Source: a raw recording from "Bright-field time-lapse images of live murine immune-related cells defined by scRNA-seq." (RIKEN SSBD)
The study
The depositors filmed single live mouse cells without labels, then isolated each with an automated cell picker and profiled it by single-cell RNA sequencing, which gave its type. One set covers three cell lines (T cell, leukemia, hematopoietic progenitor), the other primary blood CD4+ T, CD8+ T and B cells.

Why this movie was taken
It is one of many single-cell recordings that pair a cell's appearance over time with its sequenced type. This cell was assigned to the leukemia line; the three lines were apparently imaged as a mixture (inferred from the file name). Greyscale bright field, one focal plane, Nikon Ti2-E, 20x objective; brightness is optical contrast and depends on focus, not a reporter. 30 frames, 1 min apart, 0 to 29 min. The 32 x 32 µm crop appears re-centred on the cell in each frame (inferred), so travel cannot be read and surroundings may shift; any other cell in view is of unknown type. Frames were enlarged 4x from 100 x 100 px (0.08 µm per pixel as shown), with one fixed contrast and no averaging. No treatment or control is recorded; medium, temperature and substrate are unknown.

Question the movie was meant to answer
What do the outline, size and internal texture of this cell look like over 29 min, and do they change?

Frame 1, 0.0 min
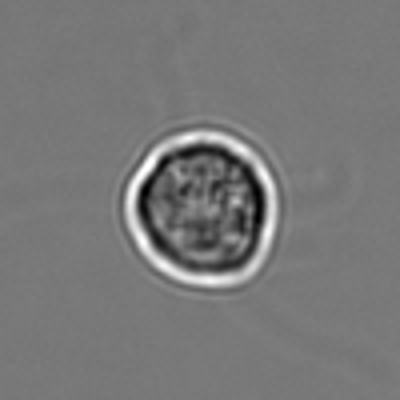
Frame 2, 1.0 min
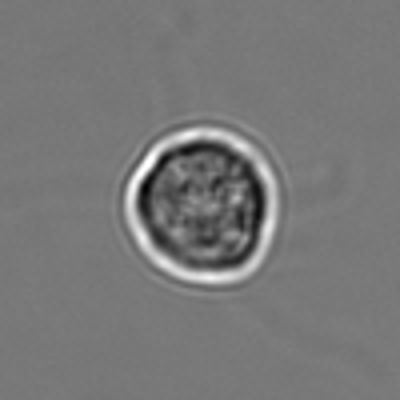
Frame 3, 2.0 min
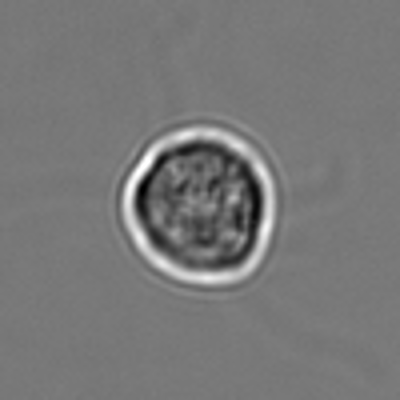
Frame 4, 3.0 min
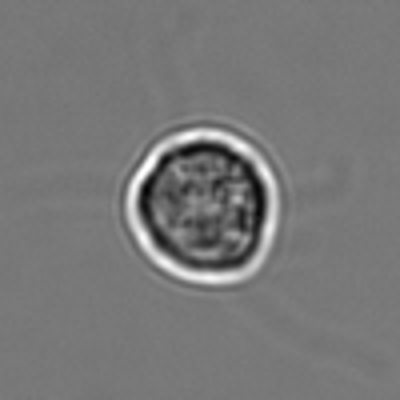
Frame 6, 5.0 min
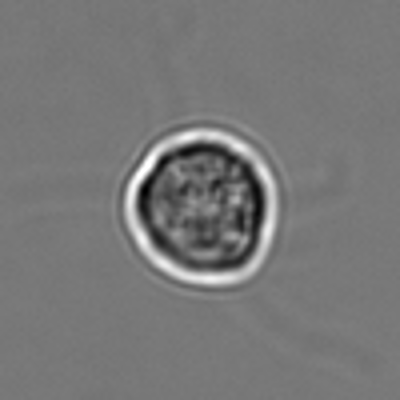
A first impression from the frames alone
Interior nearly frozen for 29 min in a cell whose line-mates rearrange within a minute. The frames show the same central patches, flank granules and basal crescent in the same order and spacing throughout. The notes record a minute-to-minute texture correlation of 0.92-0.98, against about 0.1-0.6 in three other rounded cells of the set. Crowding alone should act in those cells too, so this one may be strongly anchored, low in energy, dormant or damaged (inference). The withdrawal of its thin processes does not prove it is metabolically active, because elastic recoil after an attachment fails needs no fresh energy. The link to the same cell's transcriptome makes this unusually testable.

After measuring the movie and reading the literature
One leukemia cell's interior stays nearly motionless
For half an hour the visible texture inside one mouse leukemia cell stayed in place to within about 0.2 micrometre, while all five other cells checked rearranged within a minute; whether this cell was dead, injured or merely resting was not tested.

The tests that would decide the biology could not be run: viability, energy state, recovery of motion and the cell's own transcriptome are all unavailable. What follows separates what is seen from what is inferred.

Living blood cells keep reworking their interior, through motors, actomyosin and organelle traffic, even when round (established knowledge). In 1 of 6 cells measured, and 1 of 4 of the leukemia line, this was almost absent. Its texture matches itself at 0.99 after one minute and 0.93 after 29, and its area varies by 1% without rotation. Synthetic motion shows that the measure would fall to 0.78 for 320 nm of local displacement and to 0.44 for 640 nm. Net movement over the whole film is therefore at most about 0.16 micrometre rms. It is not zero: the slow decline exceeds camera noise, and simple blur recovers little of it.

All five other cells rearranged within a minute, at 0.34-0.70 after in-plane rotation. A more forgiving patch test, allowing local shift and rotation, gave 0.98 for this cell and 0.64-0.81 for the others, where patches from unrelated cells give 0.62-0.73. Some control patches do persist, up to 19% above 0.9. Out-of-plane rolling of the controls was not tested and could exaggerate the difference.

Repeated or averaged frames do not explain it: frames differ, a process shortens and then stops, and a neighbour enters at the end. Re-centring by the depositors hides travel, but cannot fix internal texture.

Cause is inferred. Thin processes could stop rolling but would not by themselves stop traffic inside. Death, injury or energy loss is the likeliest reading, about 60%. In Jurkat cells, the nearest opened work, ATP depletion lowers particle motion (PMC8222795), though only about two-fold and over seconds. Myosin inhibition also quietens the interior (PMC8508806). Against this, the cell is refractile within the range of active cells, does not swell or bleb, and yielded RNA good enough for a type call. A quiet living cell, including a solid-like dormant state as shown in yeast (PMC4850707), is not excluded. Early shortening of a process does not settle it, since elastic recoil would do (inference). A plate5 effect could not be tested.

The record is silent on this, and no source paper was found. Loss of internal motion with loss of energy is known; what is left as new is a single untreated cell. The practical use is quality control: texture stillness might flag arrested cells, to be checked against gene count and mitochondrial reads.

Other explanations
1. Living but quiescent or dormant cell with a solid-like cytoplasm (about 15%). For: refractile, stable, RNA recovered. Against: no stress recorded; the solid-like state in PMC4850707 was shown in energy-depleted yeast (passages read). Not excluded.
2. Living cell with firm adhesion and a strongly caged, slow interior (about 15%). For: several processes surround the cell and could stop rolling; the controls may look more active because they roll, crawl or change height. Against: anchoring the outside does not itself stop organelles; in-plane rotation and local rotation/shift do not rescue the controls. Out-of-plane rolling of the controls was not tested and could make the contrast too large.
3. Plate condition such as cold or exhausted medium (about 8%). For: the only plate5 movie. Against: a neighbour enters between 28 and 29 min, but it could drift passively. Not testable.
4. File or imaging artefact (about 2%). Against: no identical consecutive frames, a process that moves, a new neighbour, noise-scaled contrast in range. Depositor re-centring removes travel, so translation is invisible, but re-centring cannot hold internal texture fixed.

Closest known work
Nearest: PMC8222795 (opened at passages). Live Jurkat T cells before and after ATP depletion, with fixed cells as control. Same: less energy, less motion of particles and outline in a lymphoid leukemia line. Differs: induced by inhibitors, human, sub-second to seconds. Left as new: only one untreated mouse cell, still for 29 min, with a paired transcriptome.
PMC8508806 (opened): blebbistatin and ATP depletion in Jurkat; bright field used for spatial texture, dynamics measured with Fluo-4 at 0.3 s. Differs: drug-treated, other measure.
PMC4850707 (opened): organelle and tracer mobility drop in energy-depleted yeast; solid-like cytoplasm and dormancy. Differs: organism and induction.
PMC9047449 (opened): quantitative phase separation of normal, apoptotic and necrotic cells by shape and mass distribution. Differs: passages read do not score stillness.
Not opened (abstract only): PMC7514293, ATP-dependent diffusion in Jurkat; PMC6305572 and PMC7655825, imaging paired with scRNA-seq.

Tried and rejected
Rejected: repeated or averaged frames; rim inflating correlation (deeper mask, rotated-self null); an insensitive measure (synthetic motion); controls only rotating in plane or only deforming locally by up to 6 px and 40 degrees.
Results against or weakening the reading: texture does decorrelate slowly, to 0.93, more than noise allows; contrast is not that of a lysed cell; one process shortens by about 2 um; control leukemia plate1_13 has 19% of patches above 0.9 and plate1_70 has 12%, so controls keep some local structure; isolated control pairs at 29 min reach 0.69 and 0.57 (12 px mask, one pair each); the rotated-self null reaches 0.55.
Not usable: left-process tip, which runs out of the crop.
Not tested: out-of-plane rolling, viability, ATP, same-plate controls.

